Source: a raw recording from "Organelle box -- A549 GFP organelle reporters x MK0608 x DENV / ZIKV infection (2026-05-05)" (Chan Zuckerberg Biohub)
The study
Live A549 human lung adenocarcinoma cells carry one GFP organelle marker and one mCherry virus reporter. Wells combine no infection, or dengue or Zika virus matched to the reporter, with MK-0608 (an inhibitor of viral genome replication) or its solvent DMSO.

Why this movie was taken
It is one field of an uninfected, DMSO-only control well, for comparison with Zika-infected and MK-0608 wells. Top left: GFP-SEC61B, marking endoplasmic reticulum (maximum projection, perhaps not the cells' whole depth). Top right: label-free phase, one plane. Bottom left: mCherry pAL17, a Zika translocation sensor; from general knowledge, not the record, such sensors are anchored in the endoplasmic reticulum and move into the nucleus once cut by viral protease. Bottom right: merge, GFP green, mCherry magenta. Spinning-disk confocal, 0.353 µm per pixel. Only 4 frames, at 0, 6, 12 and 18 h after the first, so cells may move, divide or detach unseen. Fluorescence is reduced in size, with gamma 0.7 and fixed contrast; the brightest parts can saturate. No bleaching, drift or focus correction. Fields of one well may overlap. The field was not chosen for its content and may be uneventful.

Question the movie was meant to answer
Without virus or drug, how do the cells, the endoplasmic reticulum marker and the sensor look, and does anything change over 18 h?

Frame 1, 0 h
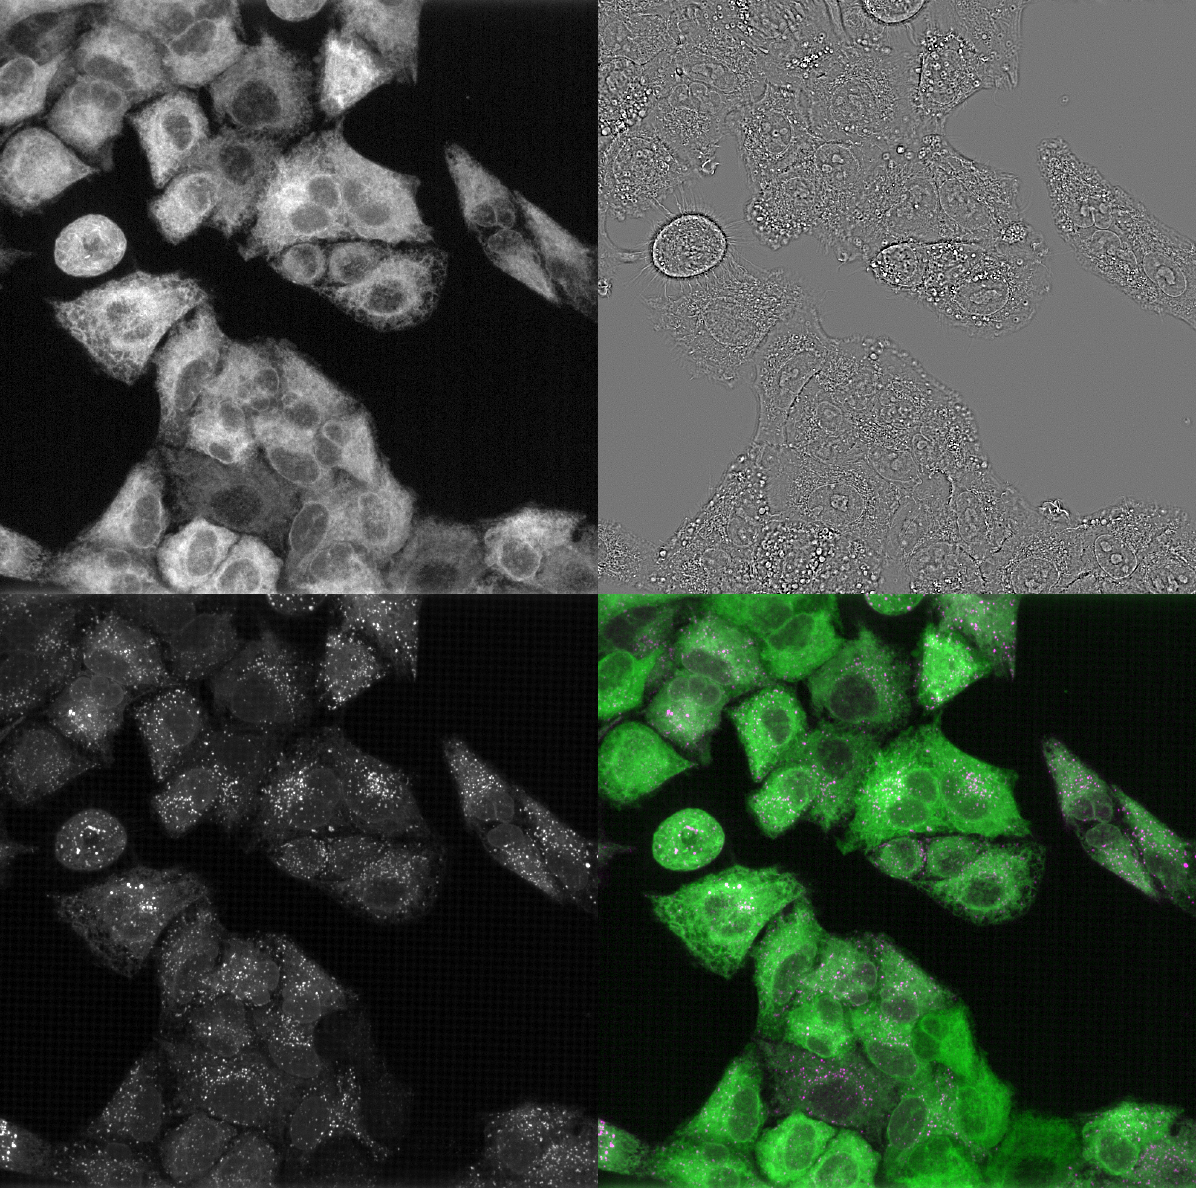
These A549 cells are spread as epithelial islands with open ground between them (roughly a third of the field), and without virus their endoplasmic reticulum (ER) has an ordinary form. SEC61B, part of the channel that feeds new proteins into the ER, reports where that membrane lies, not how hard it works: it makes a dense sheet around each nucleus, continuous with the nuclear envelope rim, and loosens into a lacy network at thin cell margins. A few nuclei are already lobed or paired. Zika is known to gather this membrane into perinuclear replication compartments [PMC10754076], where its protease would cut the sensor and free mCherry to enter the nucleus. This well shows what the reporters do without that cut.

The sensor is uncut as far as its location can tell: nuclei are mostly dimmer than the cytoplasm beside them, typically about two-thirds as bright, with a faint ER-like haze and nuclear rims. Bright cytoplasmic puncta, often clustered beside the nucleus, are therefore a baseline feature here; they may be lysosomes, where red fluorescent tags can be cut from their fusion and accumulate [PMC10085801], or aggregates. Expression varies, and some SEC61B-bright cells carry almost no sensor, so they could not report infection.

One rounded cell, still tethered by retraction fibres and with SEC61B excluded from a small irregular central area, is probably in mitosis, when the spindle sits in a zone largely free of ER [PMC9066052]. The culture appears healthy and has room to grow.

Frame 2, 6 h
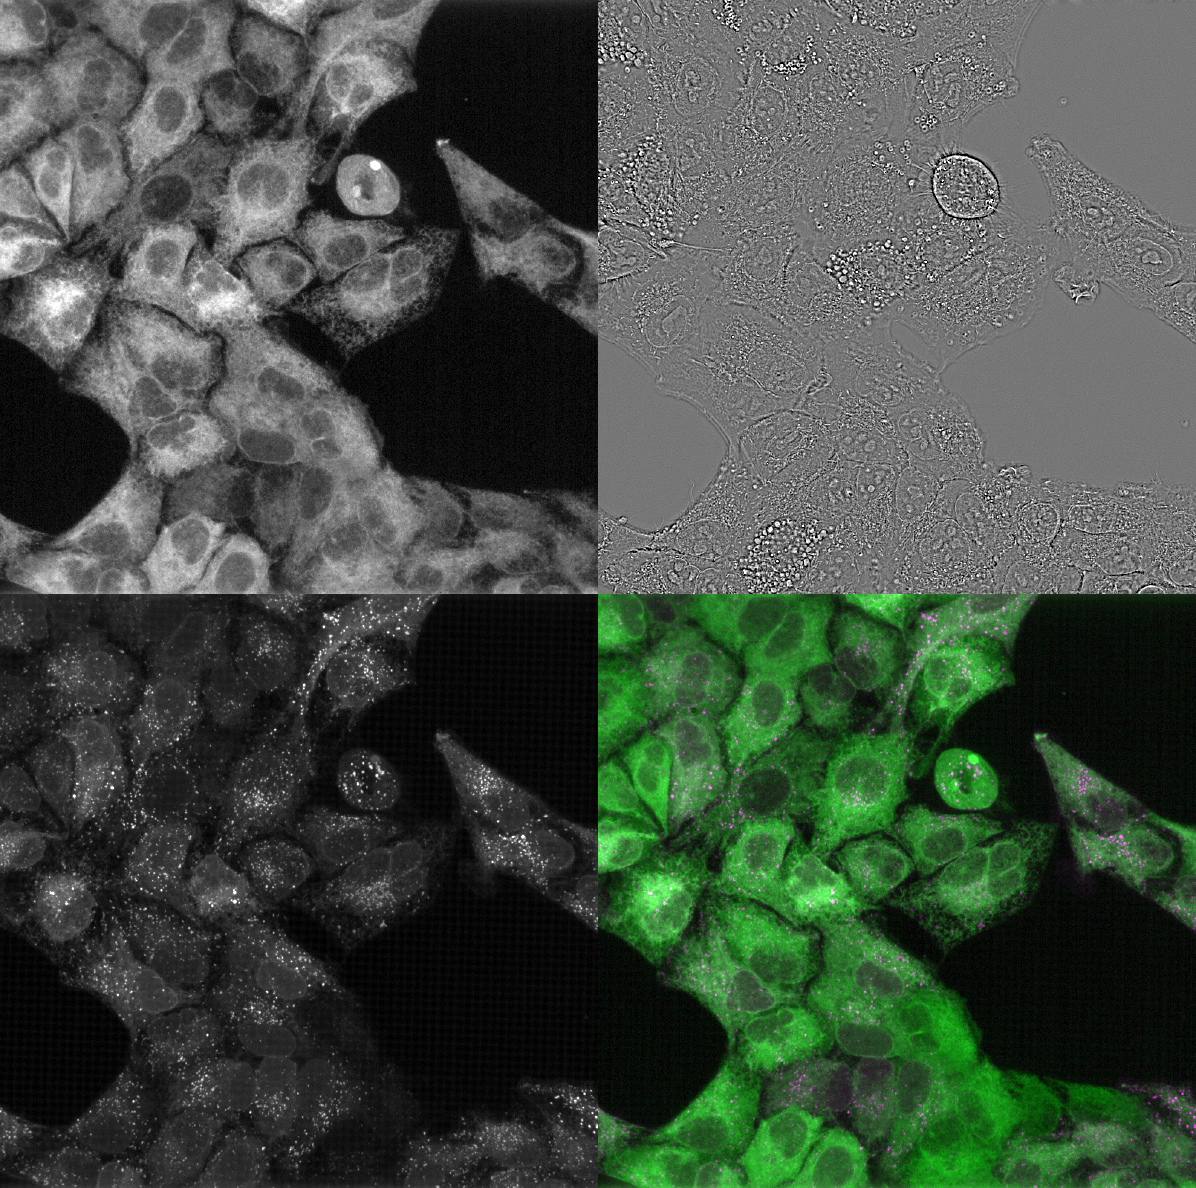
The epithelial islands have joined: cells have spread and migrated into the open ground, so the channel that separated the upper and lower groups at 0 h is now bridged by flat, touching cells. Division probably contributes. In the lower group, one SEC61B-dim cell with a single nucleus at 0 h has given way to two adjacent, equally dim cells in the same place, most simply its daughters, though the division itself fell between frames. The earlier rounded cell is no longer identifiable where it stood, which fits exit from mitosis and respreading, but its daughters cannot be picked out.

Another rounded cell now sits at the island edge, its SEC61B surrounding an irregular excluded centre, again probably mitotic. Its two very bright SEC61B patches may be stacked or aggregated ER membrane; such patches are rare here but become common beside nuclei in a Zika-infected field of this experiment, so a single one is not proof of infection. Elsewhere the ER keeps its usual nuclear rims, dense perinuclear sheets and lacy networks in thin margins, while several nuclei are lobed or paired.

The sensor stays punctate with a faint ER-like haze. A few nuclei match or slightly exceed their cytoplasm, but without viral protease this is probably background, setting a floor for scoring infection.

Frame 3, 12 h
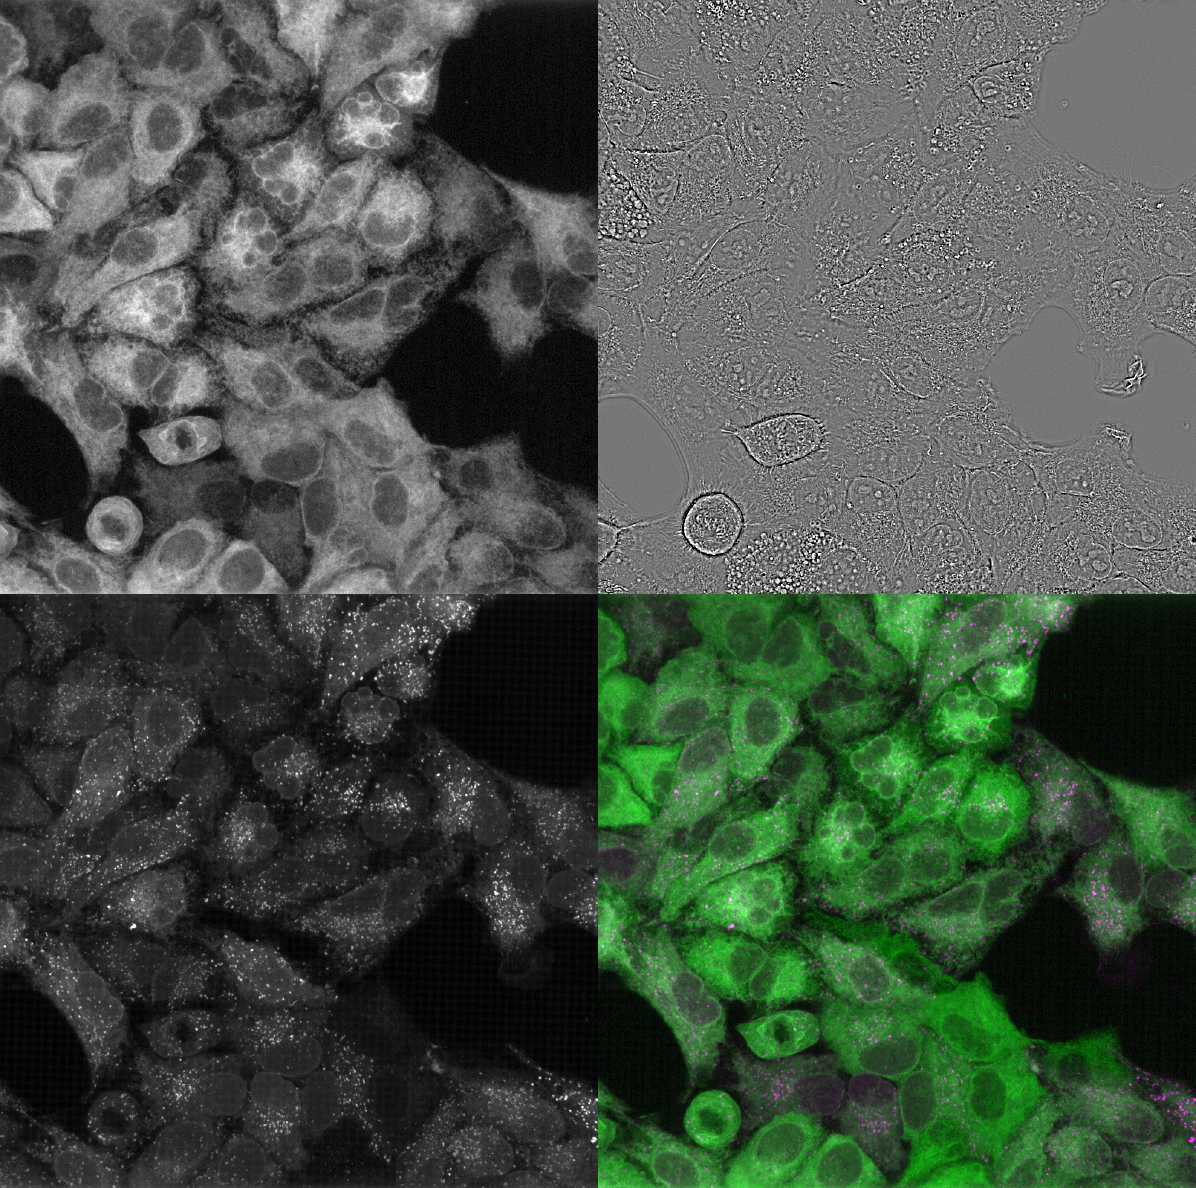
The monolayer keeps closing: cells from the main island have spread across the gap and now touch the small group opposite, narrowing the free space. Division probably continues, since two newly rounded or retracted cells show SEC61B surrounding a dark centre, as expected when the mitotic spindle and chromosomes exclude ER. The SEC61B-dim pair remains side by side, each with its own nucleus. The 6 h rounded cell is no longer identifiable, so its fate is unknown.

Several neighbouring cells now show clusters of small round compartments, each outlined by SEC61B around a dense ER centre. Lobed or paired nuclei were already scattered through the earlier frames, but not such rosettes. Their interiors resemble ordinary nuclei in both markers, and in a Zika-infected field of the same experiment freed mCherry fills similar lobed clusters, so they are probably multilobed or micronucleated nuclei rather than vacuoles, although a DNA label would be needed to prove it. Faulty chromosome segregation could produce them; so could mitotic slippage, which in other human cells yields strongly deformed nuclei [PMC13672370].

The sensor remains punctate, without clear nuclear accumulation. These nuclear shapes therefore arise without virus or antiviral and should not be scored as infection effects.

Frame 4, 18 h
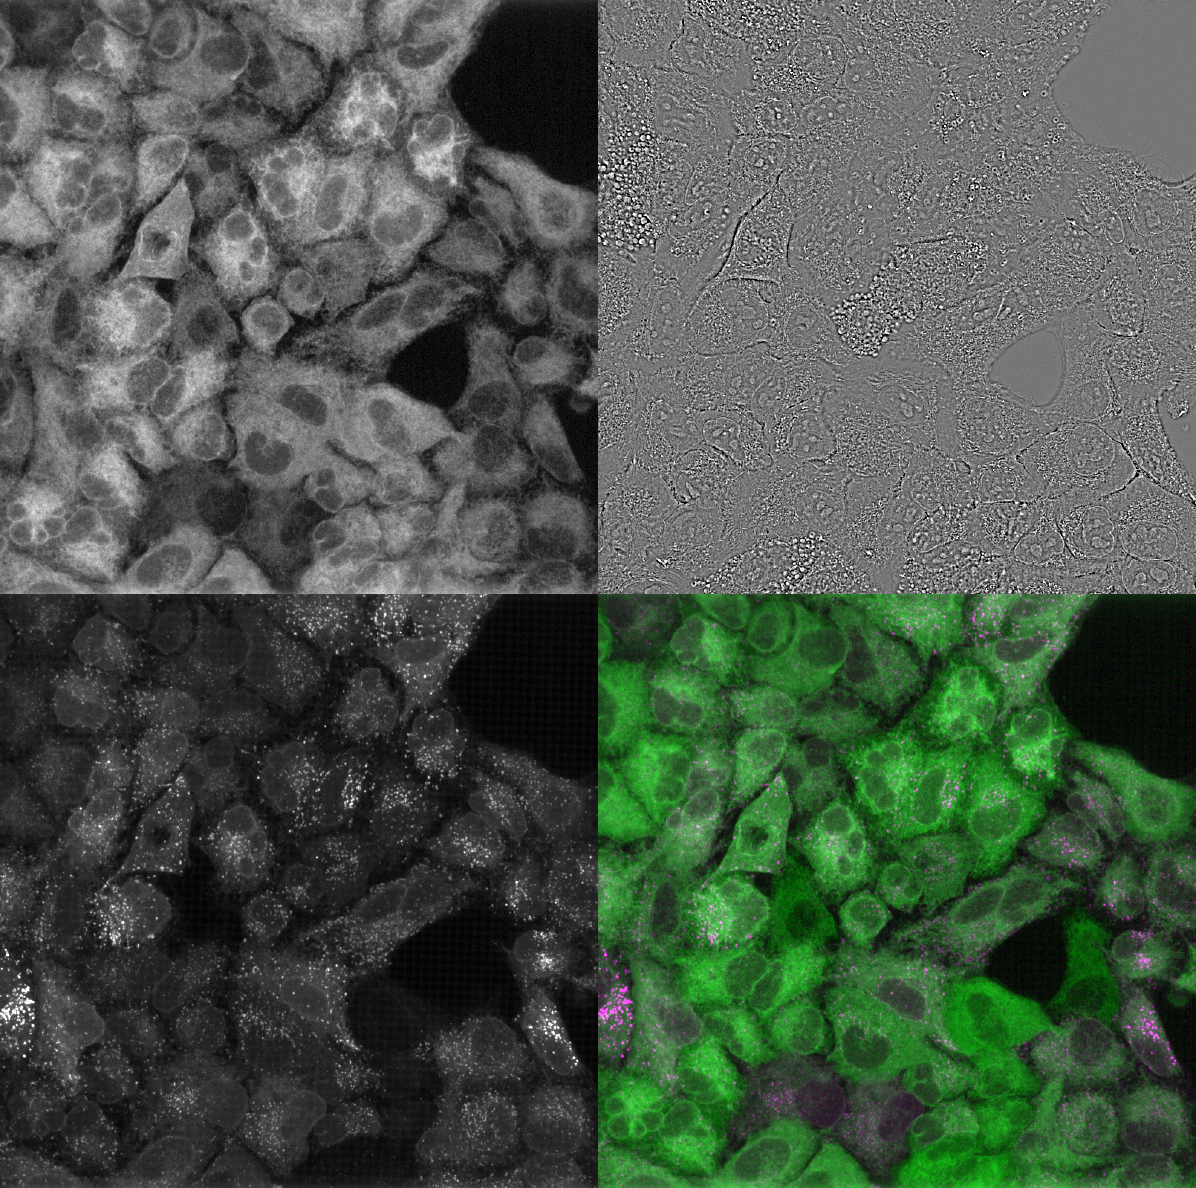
The monolayer is nearing confluence: open ground is down to roughly 5–8% of the field, the gap at the left has closed and the inner one has shrunk to a small hole, while cells in the lower half are packed more tightly. Spreading fills the space, and division probably adds to the crowding. Neither 12 h rounded cell is identifiable now. An angular, partly retracted cell shows both markers excluded from an irregular centre, probably another mitosis. Two small adjacent cells with SEC61B-rimmed nuclei could be recent daughters, but shrinkage or overlap is possible.

Several cells with clustered, SEC61B-outlined compartments appear to persist near their 12 h positions, and another conspicuous cluster lies in the lower group. Their persistence in attached cells argues against rapid apoptotic fragmentation and fits lasting nuclear lobulation or micronuclei.

Sensor puncta are very bright in a few cells, probably through accumulation or uneven expression. Nuclei are still typically about two-thirds as bright as the cytoplasm beside them. Nuclear lobes can outshine the thin cell margin, but stay dimmer than the ER-dense, puncta-rich cell centre, so cell thickness and ER density probably explain the contrast. None shows strong filling, whereas about a third of nuclei in a Zika-infected field are by now more than 1.5 times brighter than their surroundings: this is the virus-free baseline.

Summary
These uninfected A549 cells behave as a growing, migrating epithelium whose ER keeps its overall form while cells move and divide. At 0 h they form islands separated by open ground, 30–40% of the field depending on the channel used. By 6 h spreading has bridged the channel between islands, by 12 h the main sheet touches the small group opposite, and by 18 h only 5–8% is open, mainly a small inner hole and one corner. Rounded or retracted cells with ER excluded from the centre appear in every frame and are probably mitotic. One SEC61B-dim cell at 0 h is replaced by two adjacent dim cells from 6 h, most simply its daughters, so division helps fill the space, although none was caught in progress.

SEC61B marks nuclear envelopes, perinuclear sheets and peripheral networks throughout. A few nuclei are lobed or paired from 0 h; from 12 h several cells have conspicuous rosettes of SEC61B-rimmed compartments, probably multilobed or fragmented nuclei, which persist at 18 h. The uncut sensor should stay on the ER, as a similar reporter does [PMC9640912]; here it gives a faint ER-like haze plus bright puncta, without strong nuclear filling.

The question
The movie answers the question partly. All four frames show attached cells closing their gaps, an ER of nuclear rims, sheets and networks, and a mainly cytoplasmic, punctate sensor. What changes is cell density and, at 12 and 18 h, how many cells have rosette-like nuclei. SEC61B brightness in covered ground falls slightly (about 13%), which bleaching or thinning of spread cells could explain. Nuclear mCherry is typically about 0.7 of the neighbouring cytoplasm in every frame, with only occasional nuclei at or just above 1, so nuclear signal has a non-zero but steady floor. By the same measure about a third of nuclei in one Zika-infected field exceed 1.5 by 12–18 h. One field cannot give the full range of that floor, six-hour gaps hide division and death, and this movie alone cannot show what the virus or drug changes.

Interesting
1. Nuclear lobes surround a dense ER centre in several cells at 12 and 18 h. Freed mCherry fills similar lobed clusters in an infected field, so I am fairly confident that they are nuclear, not of their cause. Mitotic slippage [PMC13672370] or missegregation could produce them, as could phototoxicity or reporter expression; simpler lobed nuclei at 0 h, here and in another field of this well, mean imaging is not the whole explanation. A DNA dye, imaging every 5–10 min, and unimaged and parental cells would test it.

2. Some cells are packed with round, refractile vesicles in phase, at every time point, while neighbours have few. They are not the cells with the brightest sensor puncta, so the two features are probably different. Lipid droplets seem likeliest: in another A549 study droplets at day 11 had no lamellar bodies, which appeared by day 21 [PMC5085087]. Lamellar bodies or swollen endolysosomes remain possible. BODIPY, LysoTracker and ABCA3 staining would separate these.

3. SEC61B-dim cells low in the field have visible nuclear mCherry at all times, including 0 h. It roughly equals their own cytoplasm throughout, and both rise by about a third over 18 h, so it looks like higher reporter level or out-of-focus light rather than progressive release. Slow virus-independent release is not excluded; a protease-resistant sensor and optical sections would test it.

